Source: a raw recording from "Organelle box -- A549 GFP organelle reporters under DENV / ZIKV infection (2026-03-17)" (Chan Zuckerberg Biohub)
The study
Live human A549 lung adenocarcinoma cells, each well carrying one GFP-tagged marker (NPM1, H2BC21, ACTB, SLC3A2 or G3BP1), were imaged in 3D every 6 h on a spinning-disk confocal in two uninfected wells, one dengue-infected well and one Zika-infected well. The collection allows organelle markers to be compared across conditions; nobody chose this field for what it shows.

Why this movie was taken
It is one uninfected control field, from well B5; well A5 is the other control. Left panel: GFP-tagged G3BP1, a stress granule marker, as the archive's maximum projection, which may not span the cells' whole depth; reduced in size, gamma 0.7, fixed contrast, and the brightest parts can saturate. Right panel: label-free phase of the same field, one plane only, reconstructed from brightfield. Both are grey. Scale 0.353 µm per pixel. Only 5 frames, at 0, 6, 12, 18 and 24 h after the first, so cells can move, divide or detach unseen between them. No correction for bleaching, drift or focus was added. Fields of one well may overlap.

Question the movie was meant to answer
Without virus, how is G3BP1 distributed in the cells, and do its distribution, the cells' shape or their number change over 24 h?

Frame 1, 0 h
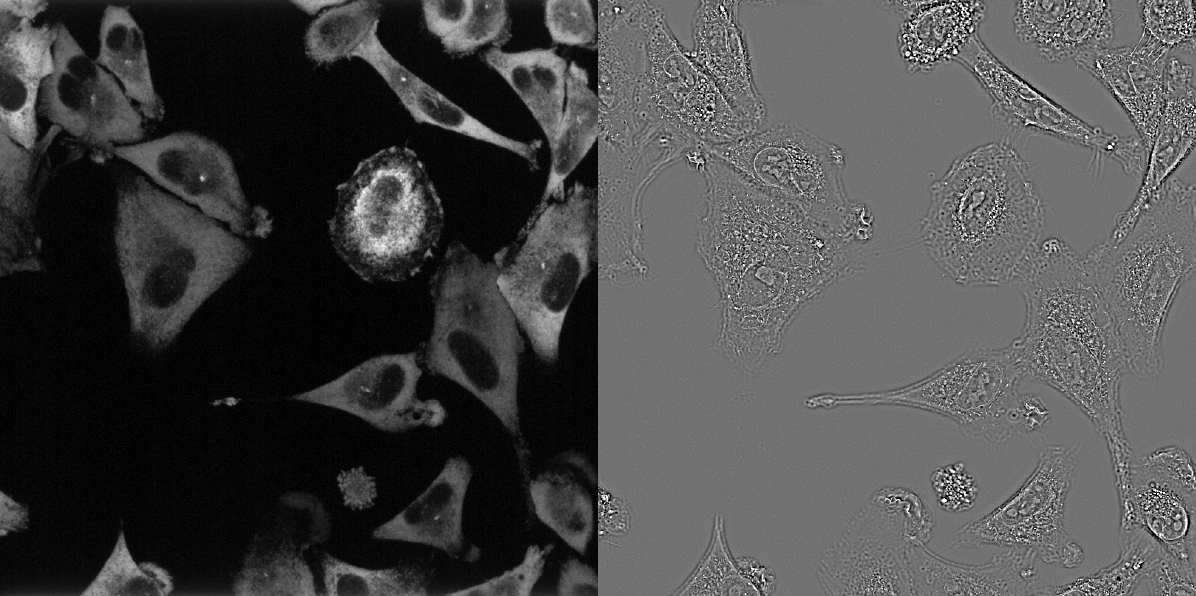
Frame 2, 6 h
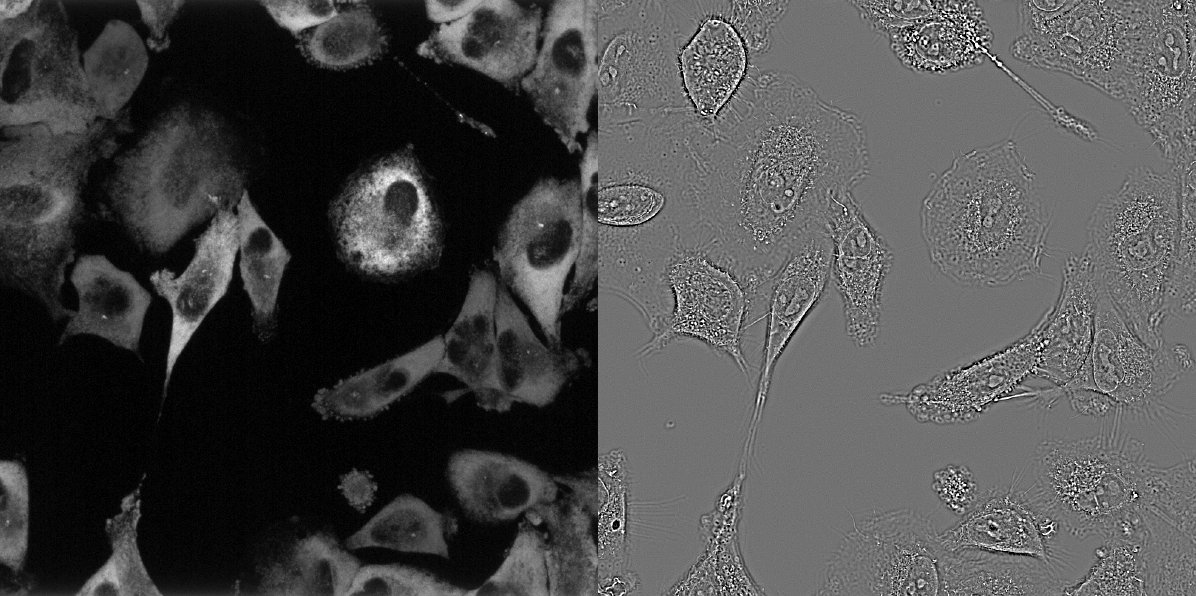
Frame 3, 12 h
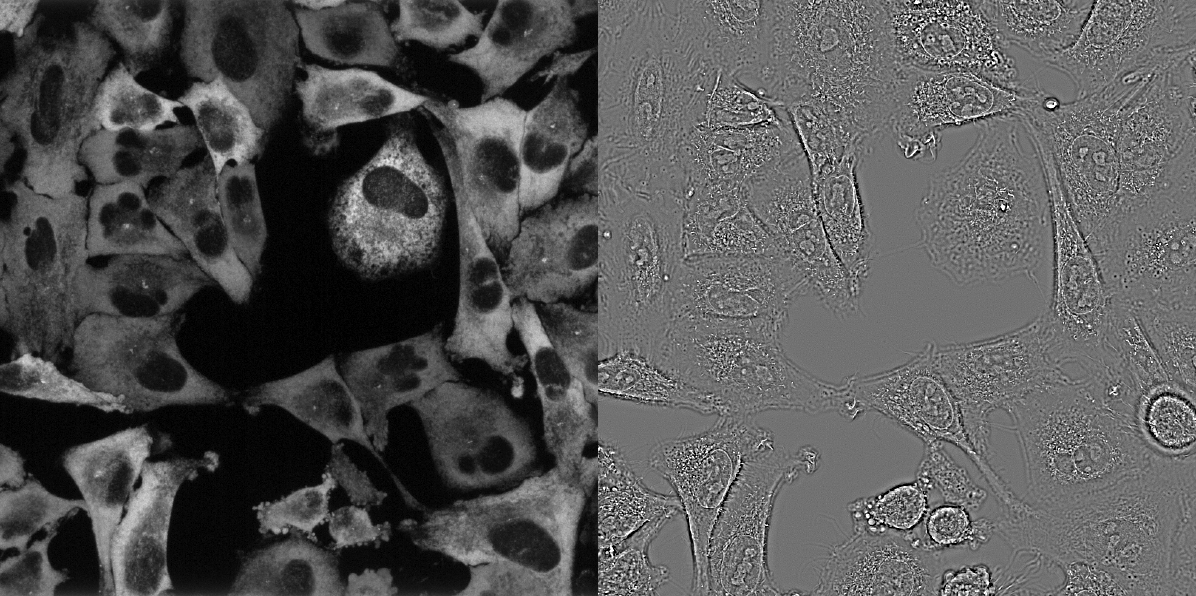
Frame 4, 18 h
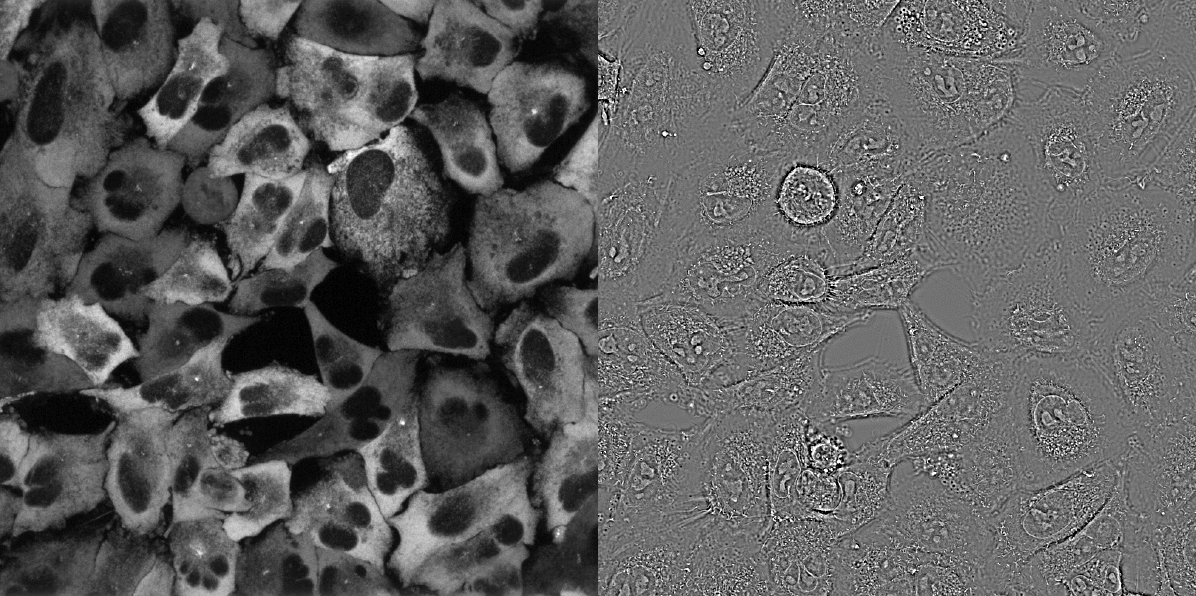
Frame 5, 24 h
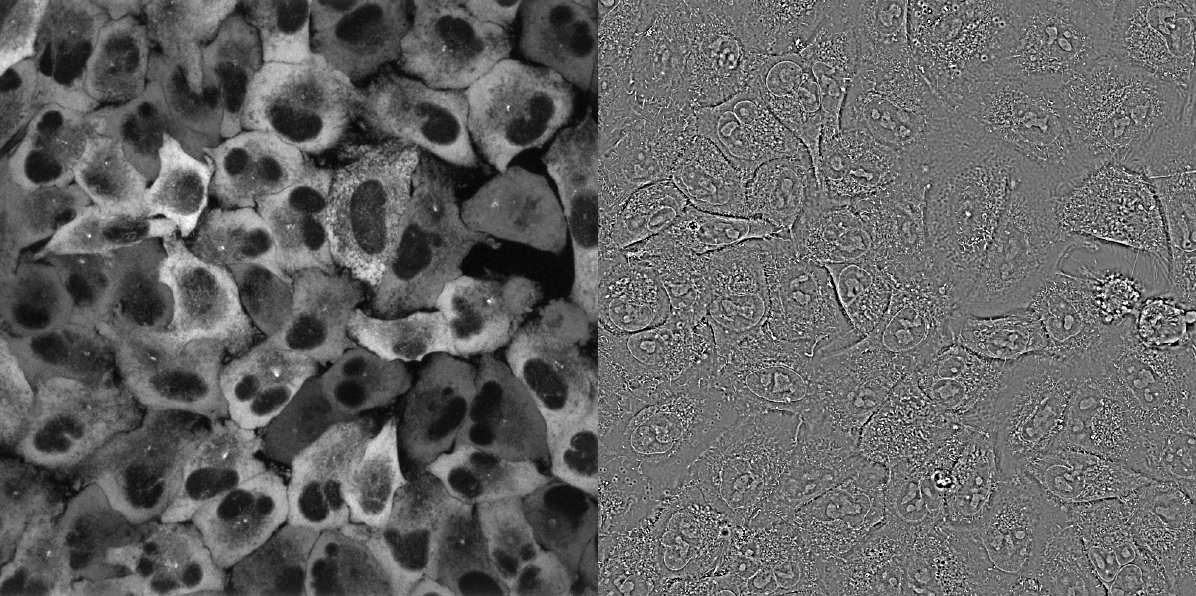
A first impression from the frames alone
Lobed, paired or multi-part nuclei are common in uninfected cells and look more conspicuous as the sheet fills. Seen: many G3BP1-excluding nuclei are two- or three-lobed or split into unequal dark bodies, a few at 0 h and more from 12 h. At 24 h some clefts contain fine G3BP1-positive lines, as if cytoplasm runs through a fold or between two nuclei. Inference: failed cytokinesis, mitotic slippage, nuclear folding under crowding, or line variation or tag effects could each explain this. A truly high rate would matter because G3BP1 or nuclear readouts in infected wells would be scored against this background. The rise may only reflect more cells and easier viewing.

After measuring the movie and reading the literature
Half of uninfected A549 nuclei look lobed
In four fields of uninfected lung-cancer cells, 105 of 206 scored nuclei looked notched, lobed or split in a flattened fluorescence image; a rise as the sheet fills was not shown, and label-free views suggest that some of these shapes come from the flattening.

G3BP1 is cytoplasmic, so nuclei show as dark shadows. The first reader noted that many shadows in an uninfected field are lobed, paired or split, and that this looks more conspicuous as the sheet fills. The tests that would settle the cause (3D stack, DNA or lamin stain, untagged cells, dense filming of mitosis) cannot be run on these files.

The first half of the observation holds. Notched, multi-lobed and split shadows are plain in the main movie from 0 h, in three other control fields from both wells, and by eye in one dengue and one Zika field from the first frame. In two shuffled galleries from four control fields, 105 of 206 nuclei (51%) were notched, lobed or multi-part and 37 (18%) showed separate dark bodies; the wells agreed, 50/103 and 55/103. One rater scored them, having seen the fields before; crowding partly reveals time, cells may recur between frames and fields may overlap, so p values are only a guide.

The second half is not shown. Frames at 0 and 6 h gave 35/78 (45%), 24 h gave 48/85 (56%), p=0.16; the second gallery alone gave 46% and 50%, and separate bodies did not rise (17/78, 15/85). Against my reading, every late estimate of all odd shapes is higher, and a crude automatic measure is higher at 24 h than at 0 h in 4 of 4 controls and both infected fields; gaps between cells contaminate it. A modest rise remains possible. Detected candidates in the main field rose from 14 to 50, so more odd nuclei are expected from numbers alone.

The projection could produce part of this. Among 65 odd shadows read in phase, at least 9 have one smooth oval outline, as expected if bright cytoplasm lies over thin nuclear edges; at least 7 have lobes or a septum in phase and at least 1 has two outlines. The rest do not decide, and phase is one plane. The shadow therefore probably overstates true lobing, by an unknown amount. One bright cleft line matches a septum in phase.

Notches did not point to the bright perinuclear G3BP1 spot more than geometry predicts (11 of 25 vs 9.2), though that test is weak.

The record is silent on nuclear shape. Lobulated and crumpled nuclei are a counted trait in A549 (PMC11647624), but I could not see its untreated percentage. The best explanation is ordinary dysmorphia of this tagged line plus projection, with some truly multi-part nuclei (about 0.65). Lobed shadows in infected wells should not be read as a virus effect without matched controls.

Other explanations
1) Failed cytokinesis or mitotic slippage: needs DNA or membrane stain or denser filming, not available. Separate bodies are 37/206 and do not rise (17/78 early, 15/85 at 24 h), and only 1 of 65 was listed with clearly separate phase outlines, plus a few main-movie crops with two outlines. Main cause 0.1; contributor likely.
2) Folding by crowding: for, the upward drift (35/78 to 48/85, and automatic share up in 4 of 4 controls); against, p=0.16, 0.83 in the second gallery, and lobed nuclei in sparse cells at 0 h. Main cause 0.1; contributor possible.
3) Tag or clone effect: needs untagged cells, not available. Main cause 0.1.
4) Phototoxicity or other imaging damage: present in the first frame (17/39), so unlikely. 0.03.
5) Notch drawn towards a bright perinuclear G3BP1 spot: tested, not supported for lobed nuclei, 11 of 25 towards the notch vs 9.2 expected, p=0.30. 0.02.

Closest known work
Nearest: PMC11647624 (opened by passage). It defines crumpled and lobulated nuclei by lamin stain, finds about 80% dysmorphic in MDA-MB-231 (60% crumpled, 20% lobulated), and scores crumpled or lobulated A549 nuclei with and without TGF-beta (Fig. 5C caption). Same: A549, lobed or crumpled nuclei as a counted class. Different: lamin stain, fixed cells, vimentin and TGF-beta. The untreated A549 percentage is not in the text and the figure was not seen, so I cannot say whether 51% is usual. Left as new: only a count of G3BP1-negative shadows in this tagged line over 24 h.
PMC5527285 (opened by passage): actomyosin and nuclear dysmorphia; A549 nuclei rupture after PPP1R12A or PPP1CB depletion. A perturbation, not a baseline.
PMC2702389 (opened by passage): A549 electron microscopy; the passages give no lobing counts.
PMC8534263 (not opened, abstract only): lobulated nuclei in ZO-2-depleted MDCK; different cell and cause.

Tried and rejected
Fully automatic segmentation took in dark gaps between cells and missed dim nuclei, so it only found candidates for scoring; this may bias the sample towards high-contrast nuclei. A first spot-versus-notch test crashed and was biased next to dark edges. The repaired test (spots at least 4 px outside the nucleus, geometric null) gave, at contrast >1.35, L 11/25 vs 9.2 expected (p=0.30), M 7/19 vs 7.1 (p=0.60), S 20/42 vs 15.1 (p=0.08). One of nine tests was nominally significant (S at >1.5, 17/29 vs 10.5, p=0.01); not claimed. Overlays show that some chosen spots were cell edges or other cells, so the test is weak. A last literature search was refused because the limit was reached.

